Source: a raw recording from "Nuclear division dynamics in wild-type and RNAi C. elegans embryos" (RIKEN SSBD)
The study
A collection of 3D time-lapse DIC recordings of early C. elegans embryos, either wild type or with one gene silenced by RNAi, made to measure nuclear division dynamics. This copy of the record lists two cts-1 RNAi recordings and four of wild-type (N2) embryos.

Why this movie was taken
It is one recording of many, not chosen for what it shows, and may be uneventful. It films one embryo after RNAi of cts-1 (T20G5.2; from general knowledge, a citrate synthase gene). There is no fluorescent marker: DIC contrast comes from optical differences within the unlabelled embryo. The six panels are six focal planes of the same embryo, 3.5 µm apart, in reading order, so a nucleus can pass from one panel to the next; they are not six embryos. Scale 0.158 µm per pixel. 180 frames, 40 s apart, 0 to 119.3 min; time since fertilisation is not recorded. Anterior is not marked. Each frame was shrunk and divided by its median brightness, so overall brightness changes over time cannot be interpreted. 19 frames are missing and appear black. The strength of silencing is not stated.

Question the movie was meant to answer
When and where do nuclei divide in this early embryo after cts-1 RNAi, and does this differ from wild type?

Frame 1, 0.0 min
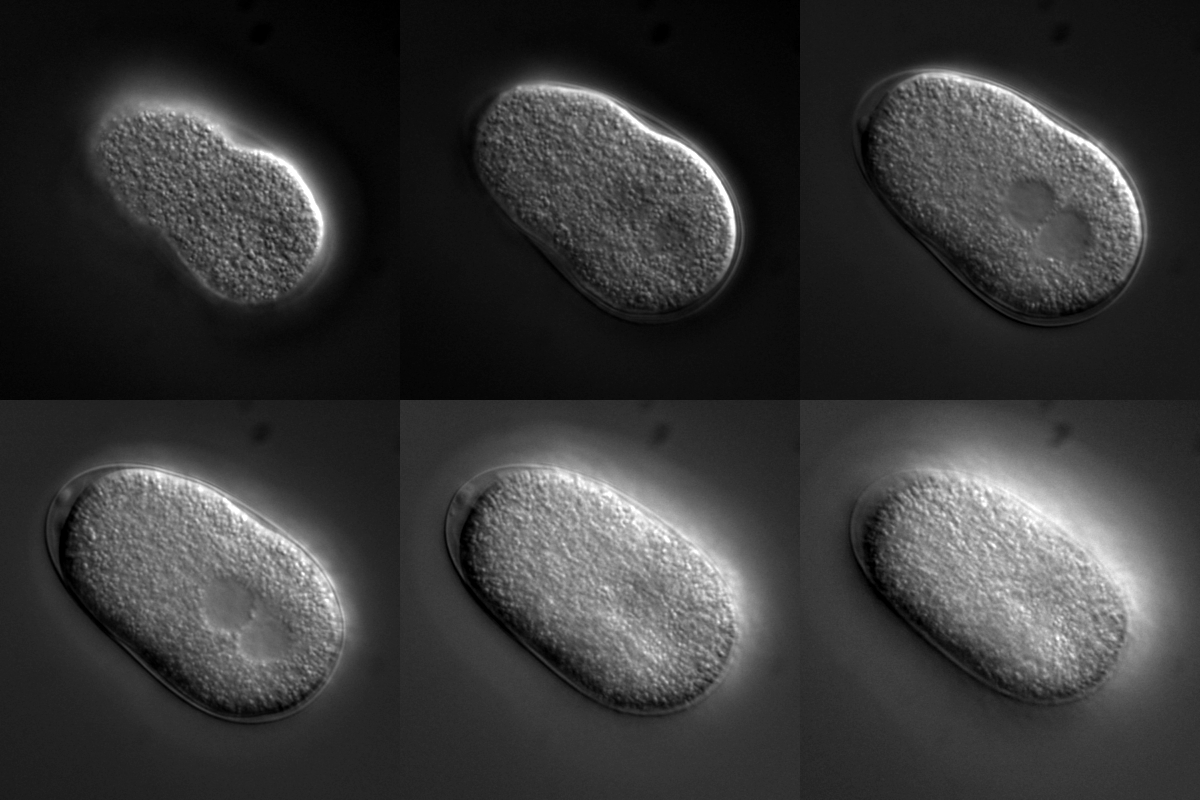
The embryo is a fertilised one-cell zygote at pronuclear meeting, with the egg and sperm genomes still in separate nuclei. Two smooth, round pronuclei lie side by side in the middle focal planes, clear because they exclude the yolk granules and other organelles that make the cytoplasm grainy. They sit off-centre, and because meeting in normal zygotes occurs in the posterior half, where the sperm pronucleus starts, the nearer end is probably posterior. A small body in the gap under the eggshell at the opposite end may be a polar body, which would fit. The waist in the uppermost plane, shallower in the next, is probably the pseudocleavage furrow, a transient contraction of the cortical actomyosin as PAR polarity is set up, rather than cytokinesis, since no spindle has formed.

In wild type, centrosomes and microtubules then centre and rotate the pronuclear pair, the envelopes break down, and a posteriorly displaced spindle cuts a larger AB from a smaller P1. The experiment asks whether depleting cts-1, which encodes the citrate synthase that feeds acetyl-CoA into the mitochondrial TCA cycle, changes when or where such divisions occur, for example by limiting ATP. So far, meeting has been reached with no obvious defect, though knockdown strength is unknown.

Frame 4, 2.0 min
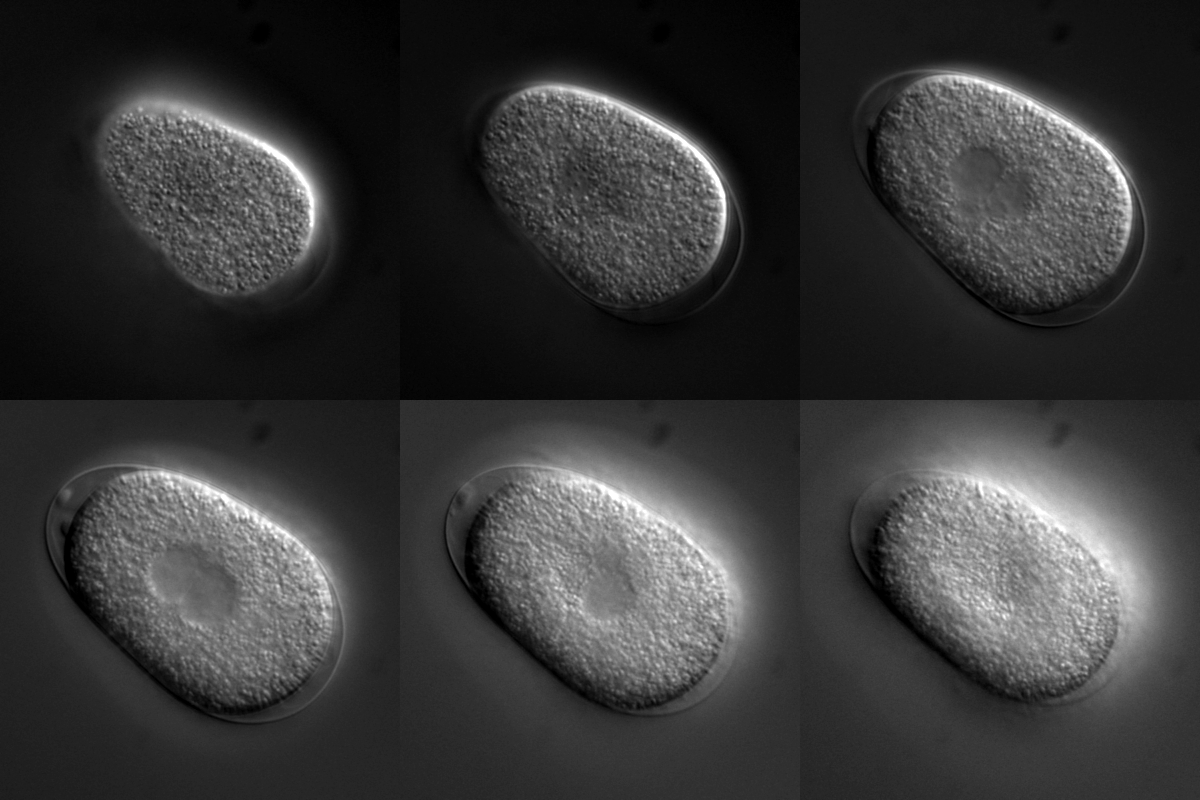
The microtubule machinery is now centring the paired pronuclei. Over these two minutes the pair travels steadily away from the presumed posterior end, by about a fifth of the cell's length, and reaches roughly the middle. In other work, dynein moves the centrosomes and attached pronuclei this way, probably by pulling on microtubules from cytoplasmic organelles. The pair also appears to tilt in depth, one pronucleus sharper in an upper plane and clear nucleoplasm now extending into a deeper one, as expected if it is rotating partly out of the focal plane. Rotation aligns the centrosomes with the long axis, but they cannot be resolved here. The clear zone stays smoothly bounded, with no spindle or definite envelope breakdown.

The waist has largely relaxed without splitting the cell, supporting pseudocleavage. As it smooths, the cell shortens and withdraws from the eggshell, mostly at the presumed posterior end, probably as cortical contractility redistributes. Centration shows no obvious stall after cts-1 RNAi.

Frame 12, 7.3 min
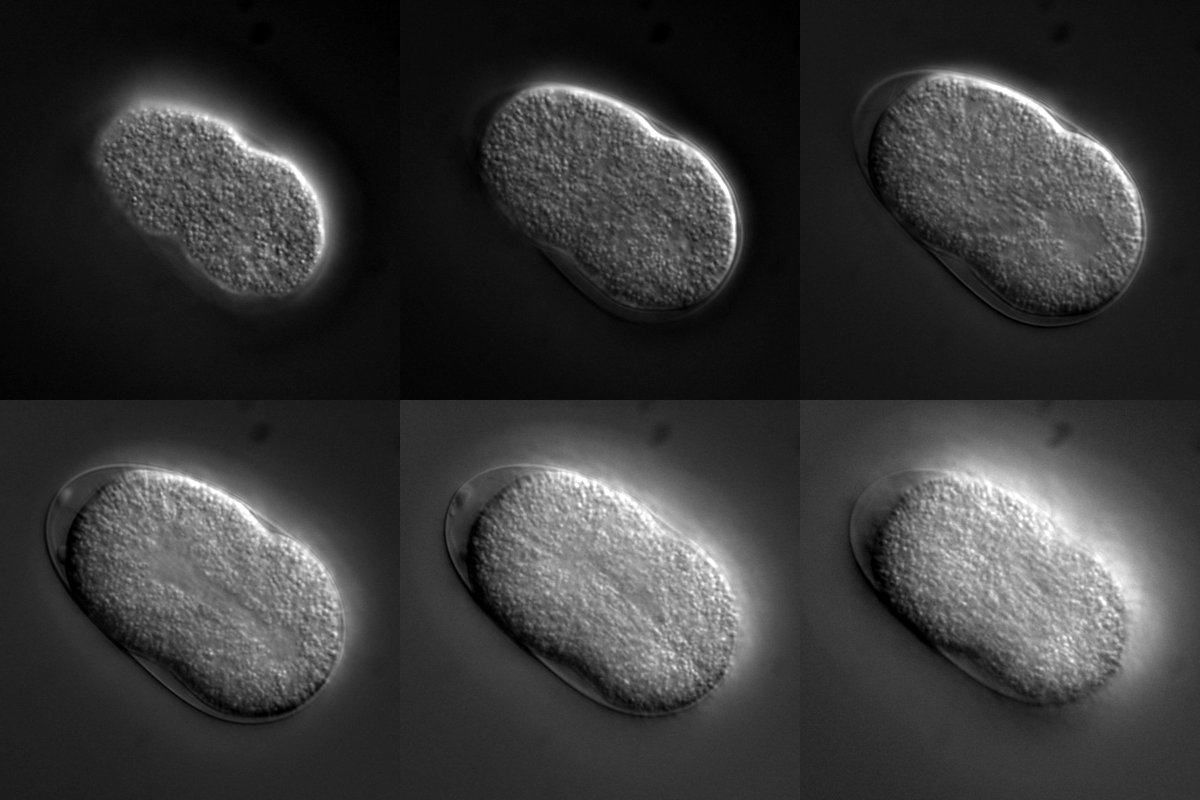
The zygote has passed through mitosis into late anaphase and begun cytokinesis. Its pronuclear envelopes probably broke down between 2.7 and 4.7 min, because the smooth double outline seen at 2.7 min becomes a smaller, ill-defined clear patch. By 6.7 min, granule-poor zones lie well apart along the long axis, probably marking the spindle poles and their asters, whose dense microtubules exclude yolk. The two zones are sharpest in different focal planes, so the spindle is probably tilted in depth. Chromosomes cannot be resolved.

The cortex barely indents at 6.7 min, then furrows on both flanks by 7.3 min. In other work, spindle signals activate RhoA to build this actomyosin ring. Unlike pseudocleavage, this furrow accompanies pole separation. The cell also lengthens, closing the gap at its presumed posterior end.

The posterior zone lies nearer its end, but the furrow is still close to mid-length, so the eventual size asymmetry is unsettled. This pace gives no sign of mitotic arrest after cts-1 RNAi.

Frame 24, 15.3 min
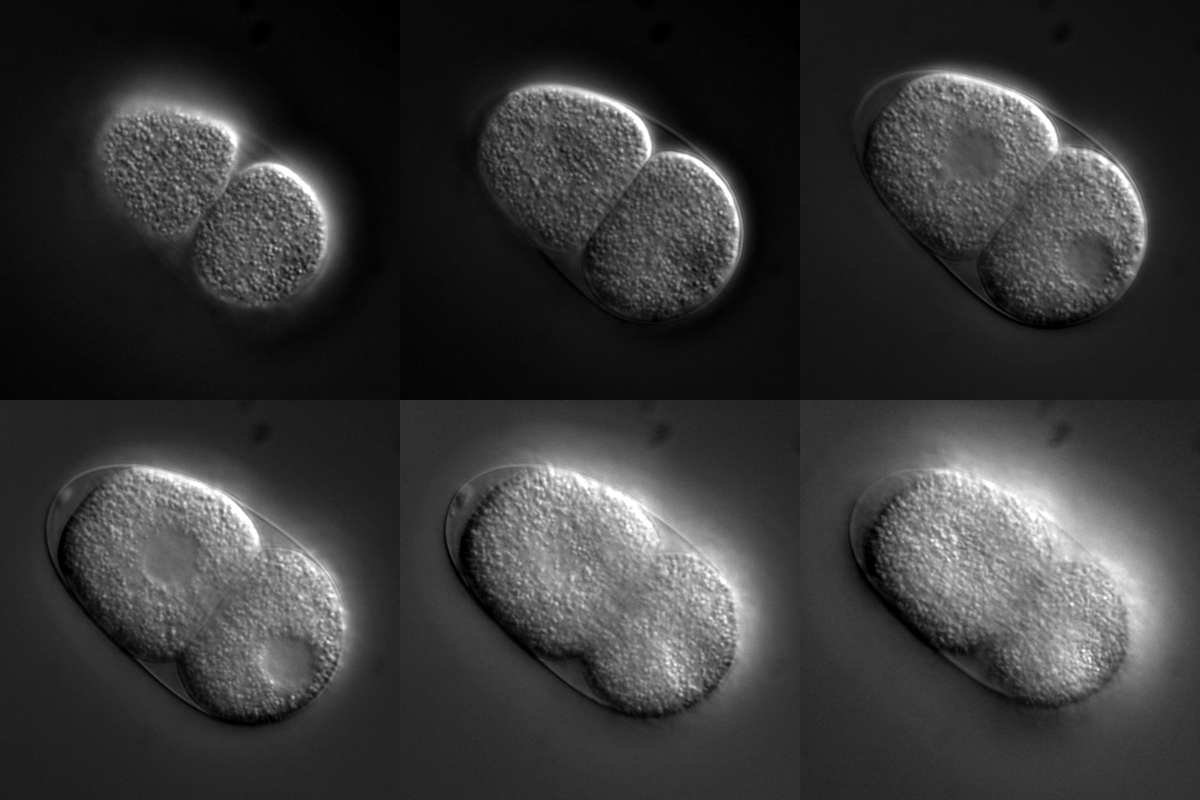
The embryo has completed its first cleavage and both daughters have rebuilt interphase or early-prophase nuclei. The furrow cuts deep by 8.7 min, and by 10.0 min a continuous boundary separates the cells, which press into a broad contact. The presumed anterior cell is larger, so the size asymmetry left open earlier now fits AB and P1 and supports the assigned polarity.

As the spindle disassembles, envelopes probably re-form around the chromosomes. Ill-defined clear patches near 10–11 min become smooth, round nuclei by 12.7–14.0 min, probably swelling through nuclear import. AB's nucleus moves away from the new boundary to near its cell centre, while P1's shifts toward the posterior end. Centrosomal microtubules probably position both, although no centrosomes are resolved.

Both nuclei remain intact at 15.3 min, so the second divisions have not begun. In wild type AB normally divides before P1, so their order is the next test. The asymmetric first division shows no obvious defect after cts-1 RNAi.

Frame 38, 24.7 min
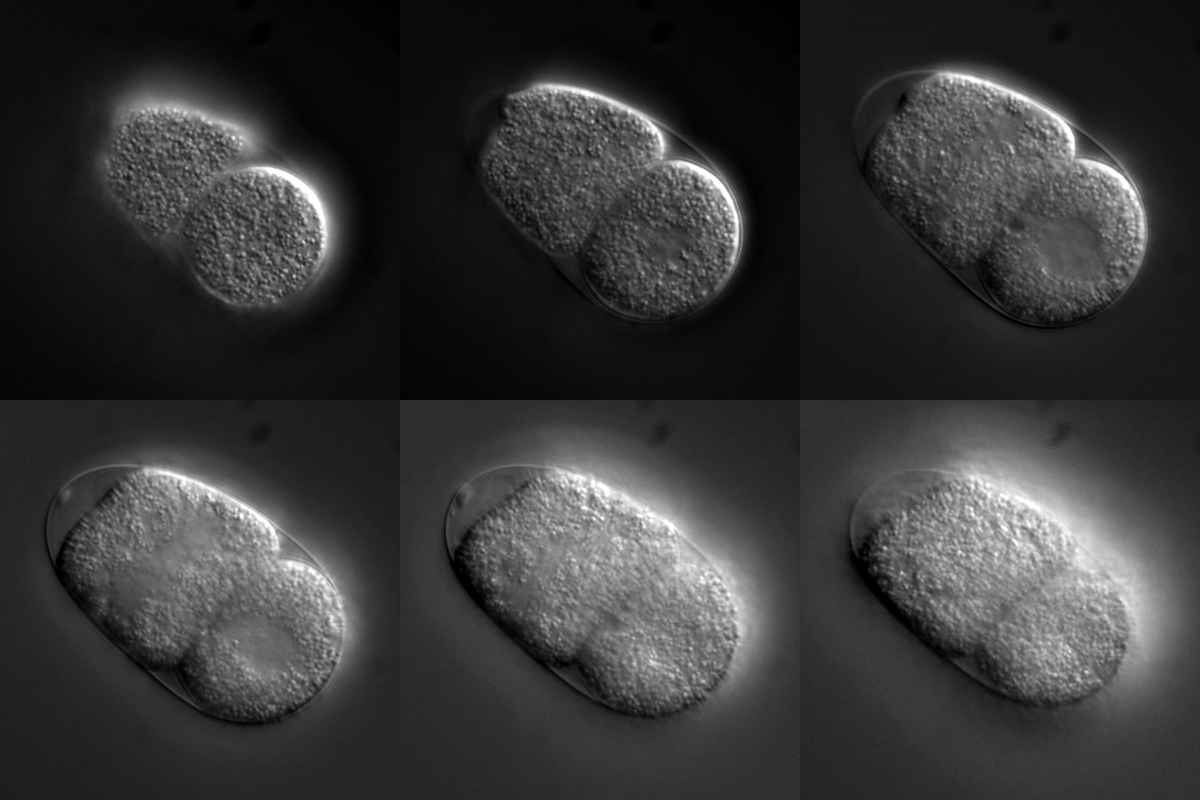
AB has entered mitosis ahead of P1, answering the question of order in the normal way. AB's nucleus stays round and smooth through about 20 min, then shrinks to an ill-defined patch by 23.3 min with granules streaming radially around it, so its envelope probably broke down between 21.3 and 23.3 min. By 24.7 min two diffuse clear zones lie apart, roughly across the embryo's long axis, probably spindle poles in anaphase. AB also flattens and draws back from the anterior eggshell, as expected if its cortex is contracting while the spindle elongates. No cleavage furrow is definite yet.

P1's nucleus moves from the posterior end toward its cell centre and enlarges. It remains a single clear zone, but its edge is softening, so breakdown may be near. P1 rounds up and bulges into AB, probably through rising cortical tension. In other work, PLK-1 enrichment in AB and checkpoint activity in P1 produce this delay. The asynchrony thus survives cts-1 RNAi, though absolute timing needs the wild-type recordings.

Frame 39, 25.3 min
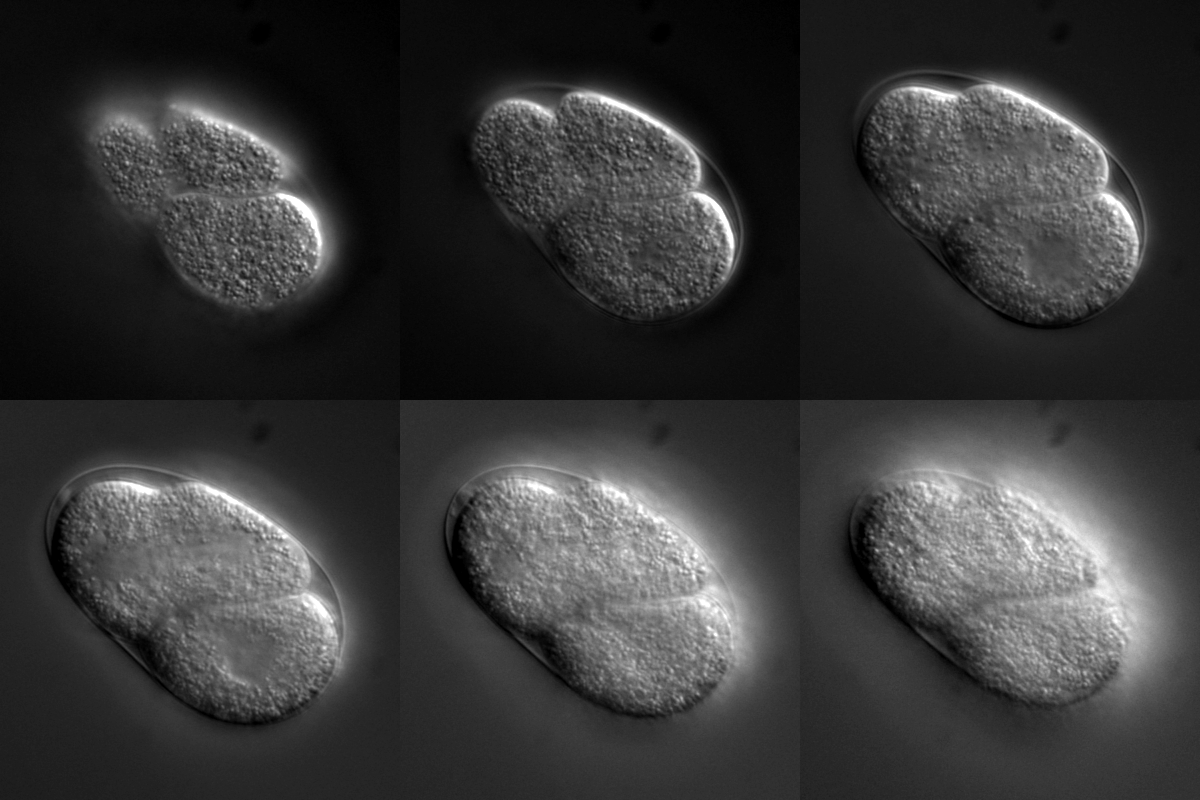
AB has begun cytokinesis, and its spindle is swinging out of its transverse orientation. Within 40 s a furrow notches AB's flank and cuts between two lobes in the uppermost planes, but deeper planes still show continuous cytoplasm, so the daughters are not separated. The ring is evidently closing unevenly, from the upper surface and one side. AB's granule-poor zones now form a longer, oblique band, consistent with anaphase elongation and a spindle skewing partway toward the long axis. In other work, the tight eggshell helps force this skew as the spindle lengthens.

The lobe nearer P1 pushes along its side, so the AB–P1 contact becomes oblique and P1 loses its rounded bulge. This lobe is probably the future ABp, which would make its side dorsal. AB also refills much of the anterior gap.

P1's nuclear region remains a single clear zone but has a more irregular edge, so envelope breakdown may be starting; no spindle is evident. AB's lead persists after cts-1 RNAi, but the pace is already slow: AB cleaves about 18 min after the zygote did, against about 12–14 min in four wild-type embryos of this dataset. Recording temperatures are not given, so the cause is open.

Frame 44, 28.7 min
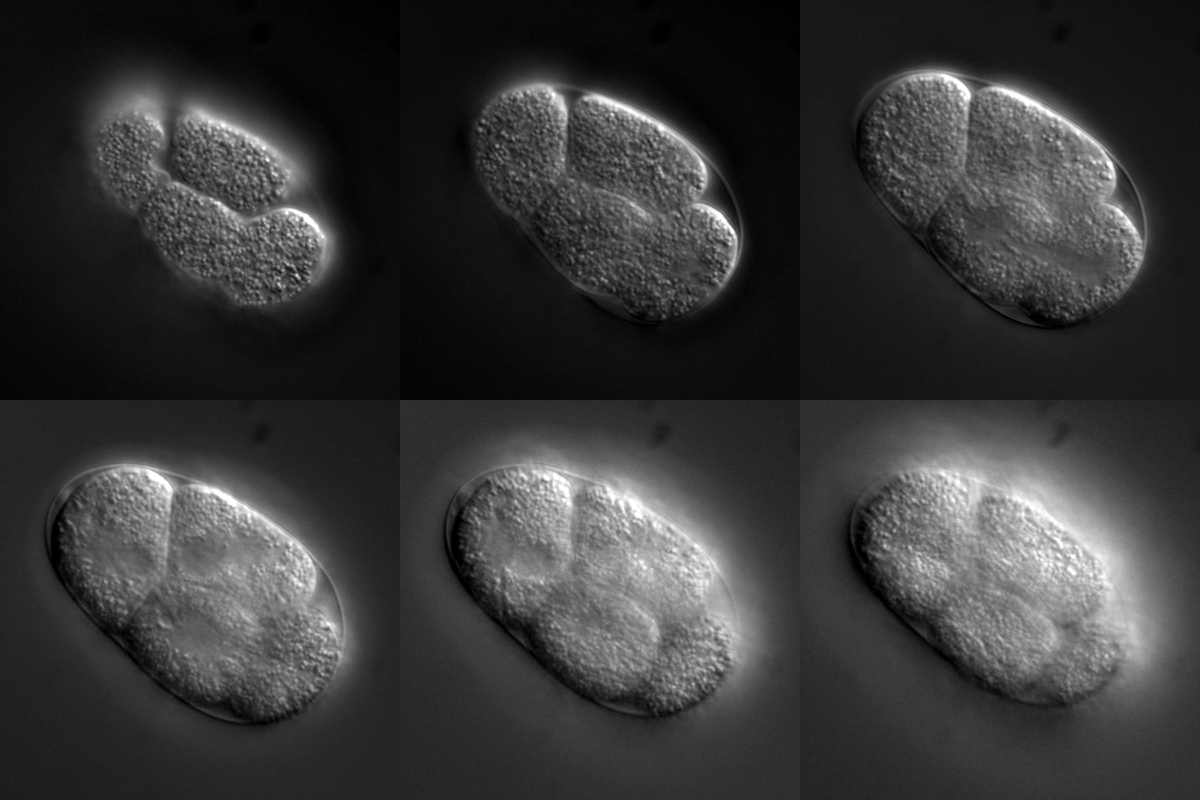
P1 has entered cytokinesis, about 3.3 min after AB, so the two-cell embryo is becoming four-celled. AB's furrow spreads through the deeper planes and by 27.3 min a continuous boundary separates ABa from ABp. Ill-defined clear patches in both daughters probably mark re-forming nuclei.

P1's round nuclear clearing loses its outline and elongates between 26.0 and 27.3 min, so its envelope has probably broken down and a spindle formed. P1 then lengthens, its anterior end sliding beneath ABp, and by 28.7 min both flanks indent. Deeper planes already show two lobes, while a clear band still spans the middle planes, so closure is incomplete. The band runs near the embryo's long axis, unlike AB's initially transverse spindle; in other work, PAR-dependent rotation aligns P1's spindle.

The larger anterior lobe is the prospective EMS and the smaller posterior one P2. ABp lies over EMS and abuts P2, supporting the dorsal assignment; in wild type that contact permits Notch signalling. Order and orientation remain normal after cts-1 RNAi.

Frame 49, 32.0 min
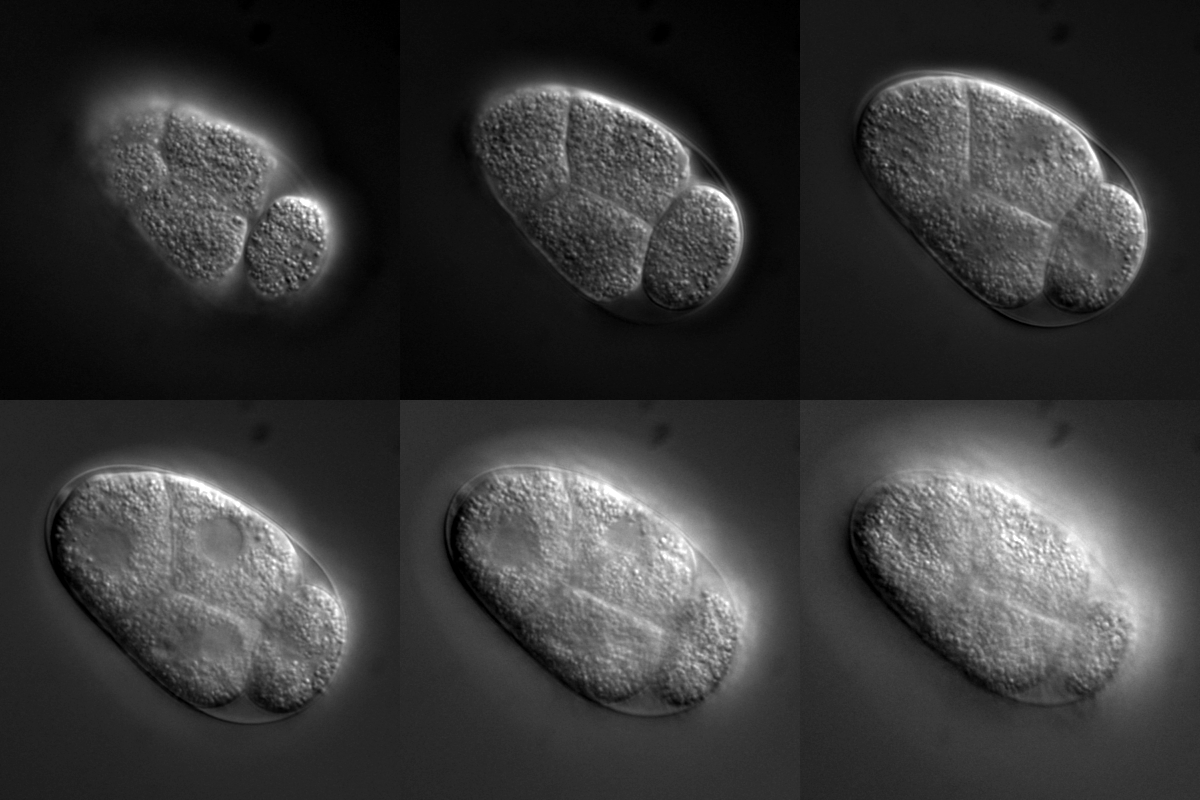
The embryo has reached the four-cell stage, with P1's division complete and nuclei rebuilding in its daughters. P1's furrow cuts almost through within 40 s, and by 30.0 min a continuous boundary separates EMS from the smaller P2, so the asymmetry suggested earlier is now established.

ABa and ABp are further ahead: their ill-defined patches become round, smooth-edged nuclei by 31.3–32.0 min, probably as re-formed envelopes import protein and swell. EMS and P2 have clear central zones with less distinct edges, consistent with their later exit from mitosis.

The cells also pack together. The notch between ABa and ABp closes and ABp's contact with EMS straightens, probably as cortical tension relaxes after cytokinesis and adhesion spreads the contacts. P2 stays rounder, with gaps beside it in the upper planes, but touches ABp and EMS deeper down. In wild type, these contacts carry Notch signalling to ABp and Wnt signalling to EMS. The normal diamond layout persists after cts-1 RNAi.

